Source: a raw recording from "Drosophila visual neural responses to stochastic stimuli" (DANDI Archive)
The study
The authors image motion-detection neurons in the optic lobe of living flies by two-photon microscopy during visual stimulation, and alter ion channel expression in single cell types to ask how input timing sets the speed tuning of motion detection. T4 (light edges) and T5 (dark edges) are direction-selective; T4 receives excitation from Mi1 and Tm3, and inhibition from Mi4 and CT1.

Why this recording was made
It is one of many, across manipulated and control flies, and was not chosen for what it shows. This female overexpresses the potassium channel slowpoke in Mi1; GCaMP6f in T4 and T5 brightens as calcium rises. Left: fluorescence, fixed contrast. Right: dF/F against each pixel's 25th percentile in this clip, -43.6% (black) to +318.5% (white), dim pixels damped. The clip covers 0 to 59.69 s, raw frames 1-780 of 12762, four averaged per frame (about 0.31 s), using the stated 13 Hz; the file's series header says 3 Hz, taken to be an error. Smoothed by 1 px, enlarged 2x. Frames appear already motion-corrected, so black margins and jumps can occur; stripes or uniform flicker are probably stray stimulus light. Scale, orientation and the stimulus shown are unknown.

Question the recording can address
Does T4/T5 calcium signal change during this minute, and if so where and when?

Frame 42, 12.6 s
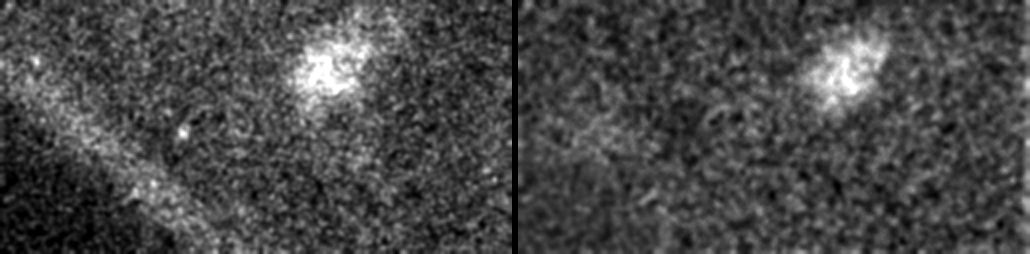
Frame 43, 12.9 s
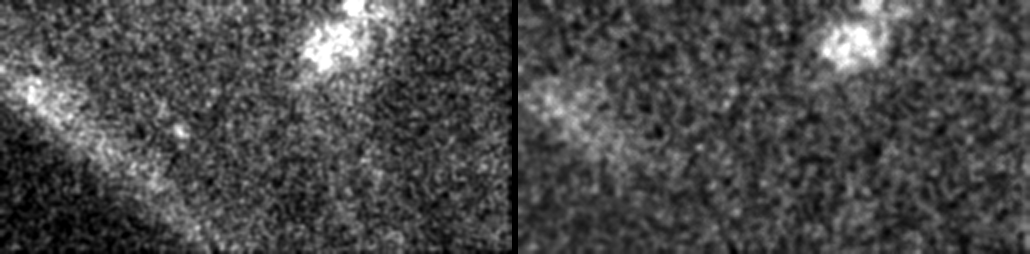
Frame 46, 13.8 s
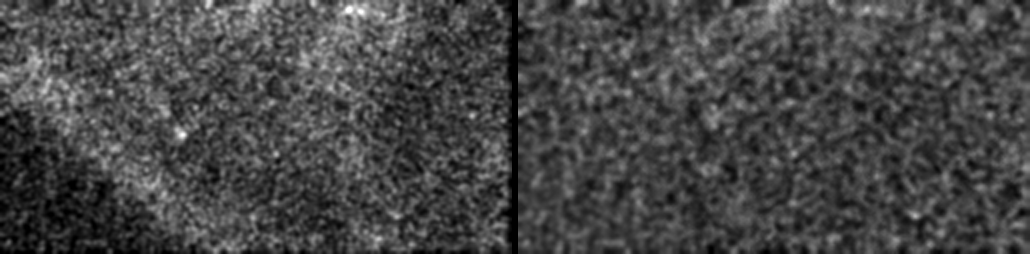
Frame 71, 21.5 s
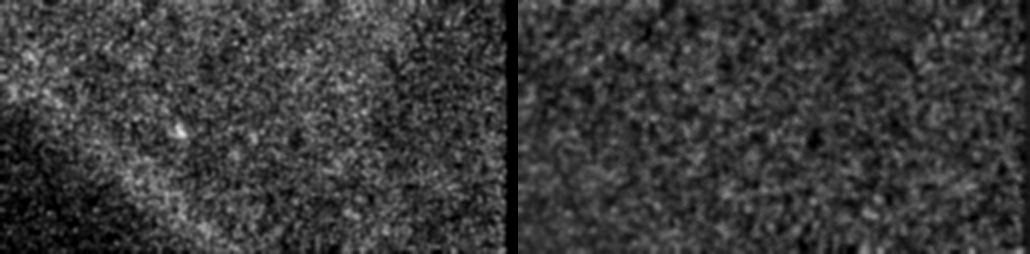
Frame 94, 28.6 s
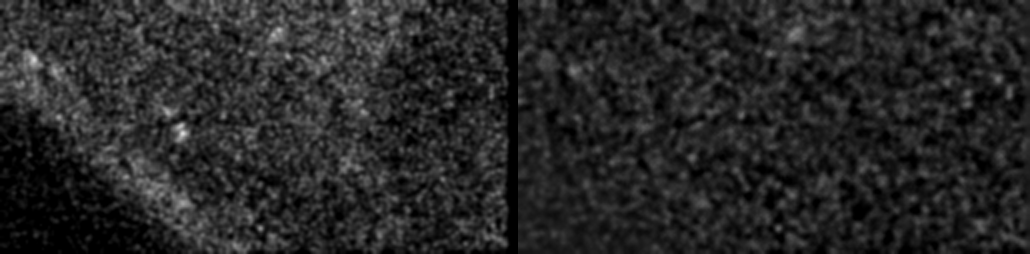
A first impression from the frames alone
One site responds to light edges of both opposite travel directions. Elsewhere the two travel directions use neighbouring, laterally offset paths. At this edge the bright focus in wave 1 (12.9 to 13.8 s) and the focus that opens wave 3 (33.5 to 33.8 s) appear to lie at nearly the same place. T4 terminals of one direction layer should not respond strongly to both directions. Possible explanations are that the two layers converge or overlap in depth here, that axons of both subtypes pass through, or that some processes have weak direction selectivity. Altered Mi1 timing could cause weak selectivity, but one clip cannot show that. The summary's statement that each path is travelled in one direction does not hold at this end.

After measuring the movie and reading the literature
One spot answers both motion directions
In one fly, one small spot at the edge of the picture lights up for bright edges sweeping in either of two opposite directions, probably because two neighbouring sets of motion-detecting fibres lie too close there to be told apart, although the tests that would prove this could not be run.

What could not be tested comes first. Whether one process or two make this spot needs a z-stack, more directions and repeated sweeps; the clip has one plane and one sweep per direction. The source paper could not be opened.

T4 terminals are sorted into lobula plate layers by preferred direction, with a mean pixel index near 0.8 (PMC5582866). In this fly one light-edge sweep drives a wave along one strand of the band and a later sweep drives a wave the opposite way along its neighbour (row against time r = -0.98 and 0.95). That these are light edges is inferred from stray screen light rising around both waves.

Seen: one spot at the field's edge answers both sweeps, 251 and 223 units, about 12 and 11 standard deviations. Registered, its index is -0.02. The image moves by no more than 1 px at those frames and the spot is separated from the rest of wave 1. It is not unique: two further balanced sites lie along the seam between the strands.

Inferred: two oppositely tuned populations lie too close to resolve. The two responses are centred about 2 px apart, and their normalised profiles differ by a slope of the same sense in 8 of 8 frame and background choices, 2.3 to 4.3 SD. One source should give no slope. Against this, the raw index profile is contaminated by wave-1 glow, the offset is near the registration step, pattern matching hardly prefers a shift, and the response times sum to about 2 frames more than at other levels. I therefore put mixing at about 70%, not higher.

Controls give limited support. In 1 of 3 (Mi1 driver only) three sites remain balanced after registration, with indices 0.05 to 0.15, so slowpoke in Mi1 is not needed for such sites. They lie within one band, so they may not be the same kind of site. In the other two controls, apparent mixed sites disappeared on registration; I had wrongly counted one of them. Neither other slowpoke fly adds a clean case.

Could processing make the result? Motion did so in other movies, but not here. Four-frame averaging, 1 px smoothing, display clipping at frames 43-44, optical projection in depth and cutting at the field edge can all merge two nearby sources into one spot; they could not create a response to both sweeps where neither existed. Merging is the explanation I favour.

The observation is real for pixels, in one spot of one fly. It is not shown for cells, and no effect of the manipulation is shown.

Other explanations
1. Naturally weakly selective processes, or cells preferring an orthogonal or diagonal direction (about 18%): not excluded; the control sites inside one band fit this as well as mixing.
2. Weak selectivity caused by slo in Mi1 (about 7%): not required, since 1 of 3 controls shows balanced sites. Whether slo makes them commoner is untested: three slo flies, one with usable stability.
3. Artefact of processing (about 5%): in other movies motion did create false mixed sites (rec_15982394: three sites went from index about 0 to -0.47 to -0.90 after registration; rec_15982581: (21,110) went to -0.68). In the main movie shifts are at most 1 px at the relevant frames, so this does not remove the focus.

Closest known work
Nearest: PMC5582866 (opened by passages). Same: per-pixel direction index in T4/T5 terminals across the four lobula plate layers. Differs: reports layer averages of about 0.8; no two-direction site in the passages read. Left as new: only one local example.
PMC8769539 (opened by passages): tuning varies with depth and position, with a broad 'noise' distribution in layers A/B. No meeting point of opposite directions in the passages read.
PMC5047565 (opened by passages): overlapping response areas, but for diagonal and cardinal motion.
PMC13211874 (opened by passages): C2/C3 block raises null-direction responses in T4/T5; different manipulation.
PMC6797552 (opened by passages): T4 axons and cell body fibres run through chiasm bundles; anatomy only.
PMC12488493 (opened by passages): T4 preferred directions vary over the eye; no such site.

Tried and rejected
- My earlier claim that the Mi4-driver control (rec_15982581) shows a mixed site: withdrawn. After registration (21,110) is 340 v 1793, index -0.68.
- Three balanced sites in rec_15982394: withdrawn, motion.
- My claim that all five movies contain oppositely driven bands: narrowed. Opposite travel (row against peak time) was seen in rec_15983292 (-0.74, 0.95) and rec_15982394 (-0.95, 0.89), as in the main movie (-0.98, 0.95); weaker in rec_15983243 (-0.84, 0.63) and rec_15983191 (-0.36, 0.94); not in rec_15982581 (-0.95, -0.89). Those traces were not registered.
- Overlap fractions per movie: not used, thresholds and planes differ.
- Gaussian fit in y for wave 1: cut by the edge and clipped.
- OFF sweeps as a test: they scarcely reach the site.

